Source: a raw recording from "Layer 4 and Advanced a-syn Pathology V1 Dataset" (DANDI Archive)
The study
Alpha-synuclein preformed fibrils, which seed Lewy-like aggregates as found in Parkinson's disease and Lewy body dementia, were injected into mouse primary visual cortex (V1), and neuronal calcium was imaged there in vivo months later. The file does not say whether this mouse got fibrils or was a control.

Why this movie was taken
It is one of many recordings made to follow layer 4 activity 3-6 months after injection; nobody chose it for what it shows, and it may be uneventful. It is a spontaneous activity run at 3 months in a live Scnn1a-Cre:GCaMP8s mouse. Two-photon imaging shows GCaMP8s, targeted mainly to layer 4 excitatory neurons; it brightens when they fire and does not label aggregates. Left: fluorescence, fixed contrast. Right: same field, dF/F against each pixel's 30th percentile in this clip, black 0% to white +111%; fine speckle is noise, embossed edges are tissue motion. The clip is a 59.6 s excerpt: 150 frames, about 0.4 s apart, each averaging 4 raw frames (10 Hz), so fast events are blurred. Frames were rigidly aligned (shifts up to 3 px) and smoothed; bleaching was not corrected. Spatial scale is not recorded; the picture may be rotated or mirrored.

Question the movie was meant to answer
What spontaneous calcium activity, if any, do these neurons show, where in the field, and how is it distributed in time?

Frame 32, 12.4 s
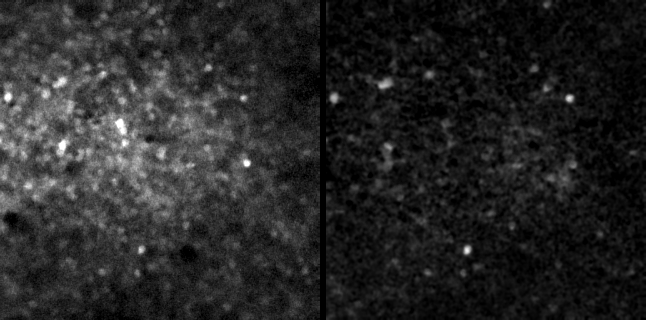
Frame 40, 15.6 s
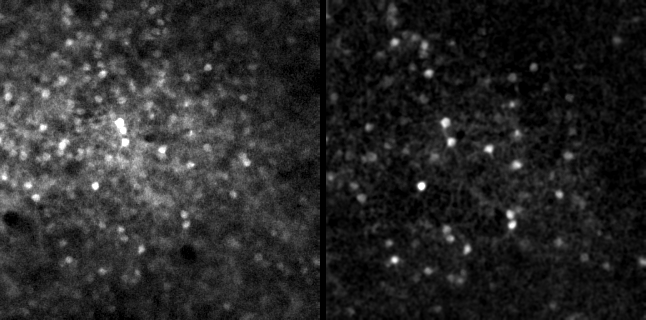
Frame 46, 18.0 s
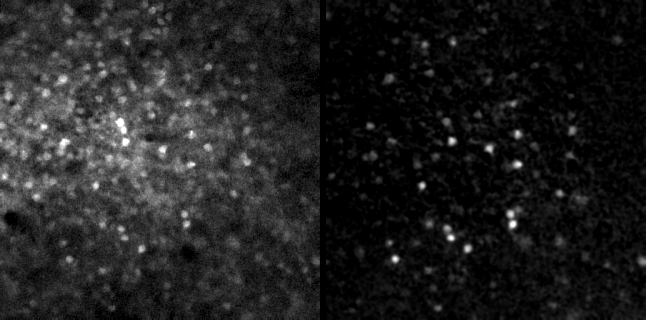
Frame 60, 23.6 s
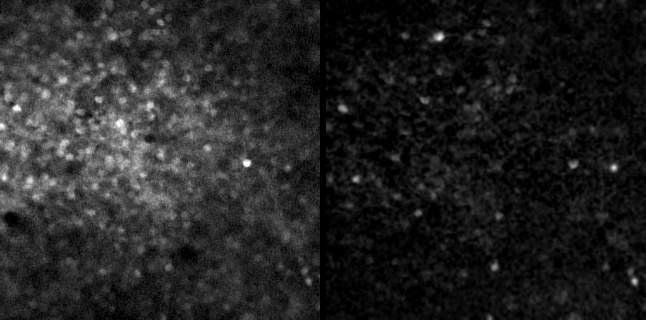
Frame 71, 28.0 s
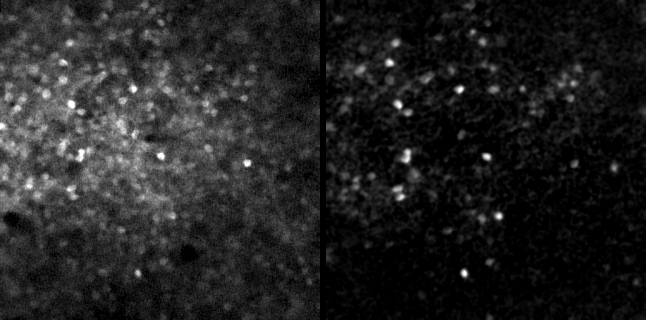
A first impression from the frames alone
A sequence of active cells, not just one set, appears to recur about 37-39 s later. My summary noted that similar cells are active near 12.4 and 48.8 s. The sheets suggest the next step recurs too. At 11.6-12.4 s the far-edge soma, upper touching pair, a flank soma and the isolated cell are lit. By 13.6-15.6 s another flank soma, the low dense-region soma, the soma by the vessel gap, the lower-edge pair and a low sparse-tissue soma follow. At 48.8-50.8 s signals at the first positions return, and by 52.4-54.0 s so do signals at the second positions. Inference: either layer 4 revisits an ordered population trajectory, or the focal plane repeats the same slow excursion, which would also give an ordered sequence. The low dense-region soma rises steeply to a strong signal in both passes, which favours firing at least for that cell. Positions were matched by eye and only two passes exist.

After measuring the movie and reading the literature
Cell groups recur; repeated firing order unproven
Many of the same visual-cortex cells light up again about 37 seconds later, roughly the earlier ones first, but the match is weak and, once every possible pair of moments is considered, no better than slowly wandering activity gives by chance.

The tests that would settle this, a third pass in the full 300 s session and raw 10 Hz onsets, cannot be run here. The corrected test that can be run did not find a repeated sequence.

Layer 4-targeted cells in this clip are busy: 302 of 351 candidate somata pass six times noise, and activity moves between groups over seconds. The first reader proposed that a passage at 11-18 s recurs in order at 48-56 s.

The return of cells is partly there. 8 of 11 named positions reach half their peak in both windows, though some are also active elsewhere; 3 of 11 do not return, and the order of the 11 is not significant (rho 0.39, p 0.23). Across the field, 46 cells are shared where 31 are expected. Same-order similarity is 0.14 against -0.04 reversed, and holds in 4 of 4 half-fields. In the second pass early cells peak about 6 s before late ones (18 vs 60 cells, p 0.008 with cells treated as independent). But 25 of 30 early cells are also active in between, and 16 of 60 late returners peak only as the clip ends.

Is the order more than slow wandering would give? Surrogates keeping each cell's slow rhythm and all correlations answer two ways. Taken alone, this window pair is unusual (p 0.022 and 0.007). Allowing for the search over all pairs, it is not (p 0.54 and 0.58). The pair was picked by eye, so the second answer applies. That test sees replay implanted in 30% of cells, mostly at 20%, and mostly misses 10-15%; a weak replay is therefore not excluded. A second surrogate type lacked power. None of five other movies shows significant ordered recurrence.

Focus drift is less likely. Texture stays steady, masked texture hardly correlates between passes, no reversed pass lies between, and decays outlast rises in 76% of 84 cells. However, the texture pixels were chosen for steadiness, a fast return stroke would hide, and no z-stack exists. Averaging blurs onsets but cannot create a match 37 s apart; the excerpt leaves only two passes.

Best reading: slow activity with partly recurring groups, order unproven (about 60%, inference). Behaviour could drive it; none is recorded. The nearest paper opened, PMC10781645, reports ultraslow oscillations without such sequences in visual cortex. The record holds no results or group labels, and no source paper was found. Nothing here bears on alpha-synuclein.

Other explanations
1. Genuine loosely ordered layer 4 trajectory: about 17%. For: fixed-window p 0.007, 4 of 4 half-fields, early before late in the second pass. Against: all-pairs p 0.54-0.58, 3 of 11 named cells fail, 25 of 30 early cells also active between passes, only two passes, 0 of 5 other movies.

2. Recurrence driven by arousal, movement, eye position or light: about 14%. Fits group recurrence; not testable, since nothing of this is recorded.

3. Repeated focal-plane excursion: about 7%. The needed test, a z-stack or static second channel, cannot be run. Against:
- texture in the least variable half of pixels is steady (frame-to-median r 0.89, SD 0.007; about 0.95 at all lags beyond 10 s)
- with active pixels masked, texture correlation between passes is -0.003 to 0.02
- no reversed pass between the two (median -0.21)
- decay is longer than rise in 76% of 84 cells
For: those low-variance pixels were chosen for being steady, so the first test is partly circular; masked off-diagonal values average slightly below the between-pass value (-0.025 to -0.05); one vessel's contrast varies 6% (0.60, 0.67, 0.64); a fast return stroke would leave no reversed pass; and traces are smooth.

4. Processing artefact: about 2%. Residual shifts are at most 0.55 px, 0.1% of pixels saturate, no steady intensity loss. Four-frame averaging (0.4 s) and our smoothing blur onsets but cannot create a match 37 s apart; rigid alignment leaves lateral jitter at 25-40 s. A single plane cannot separate depth from activity. The excerpt limits the evidence to two passes and cuts the second one short.

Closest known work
PMC10781645 (opened at passages): the nearest. Minute-scale oscillatory sequences in medial entorhinal cortex. Same: calcium imaging, spontaneous, ordered population activity over tens of seconds. It reports that visual cortex (19 sessions, 3 mice) had ultraslow oscillations but no such sequences, and suggests running speed as a source. Differs: GCaMP6m, wheel-running mice, not layer 4-targeted, no fibril study. What would be new here is only a repeated order in V1 layer 4, which is not established.

PMC8643497 (opened at passages): layer 2/3 somatosensory cortex 9 months after striatal fibrils; more spontaneous activity and more whisking-linked correlation. Passages returned do not describe recurring sequences.

PMC10060165 (opened at passages): jGCaMP8s half-rise 80 ms and half-decay about 198 ms in one of its assays, so the sensor alone should not impose multi-second envelopes.

PMC8376248 (abstract only): recurring spontaneous ensembles in V1 layer 2/3; group recurrence, not order.

PMC7318612 (abstract only): z-motion artefacts.

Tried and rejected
- Independent circular shifts (p<0.002) and per-cell jitter (p<0.001): not decisive, because they treat correlated cells as independent.
- Order rank correlation in a narrow window (rho 0.68, n=30): falls to 0.16 with slightly wider limits.
- Fixed-window phase-null p 0.007: reported, but the window was chosen after viewing.
- Component-shift surrogates: no power even for a 30% implant.
- My earlier statement that a reversed match was the strongest in the clip: withdrawn; it reflected a negative forward match, not a reversed repeat.
- My earlier 'not supported' and 'not real': softened to 'cannot tell' after the fixed-window and detection-limit tests.
- The clip's larger late resemblance is 0-7 s with 54-60 s, not the 37 s pair; the 37 s bump in the lag curve is shallow and negative (-0.11, p 0.58).
- Not possible: raw 10 Hz analysis and the full session.

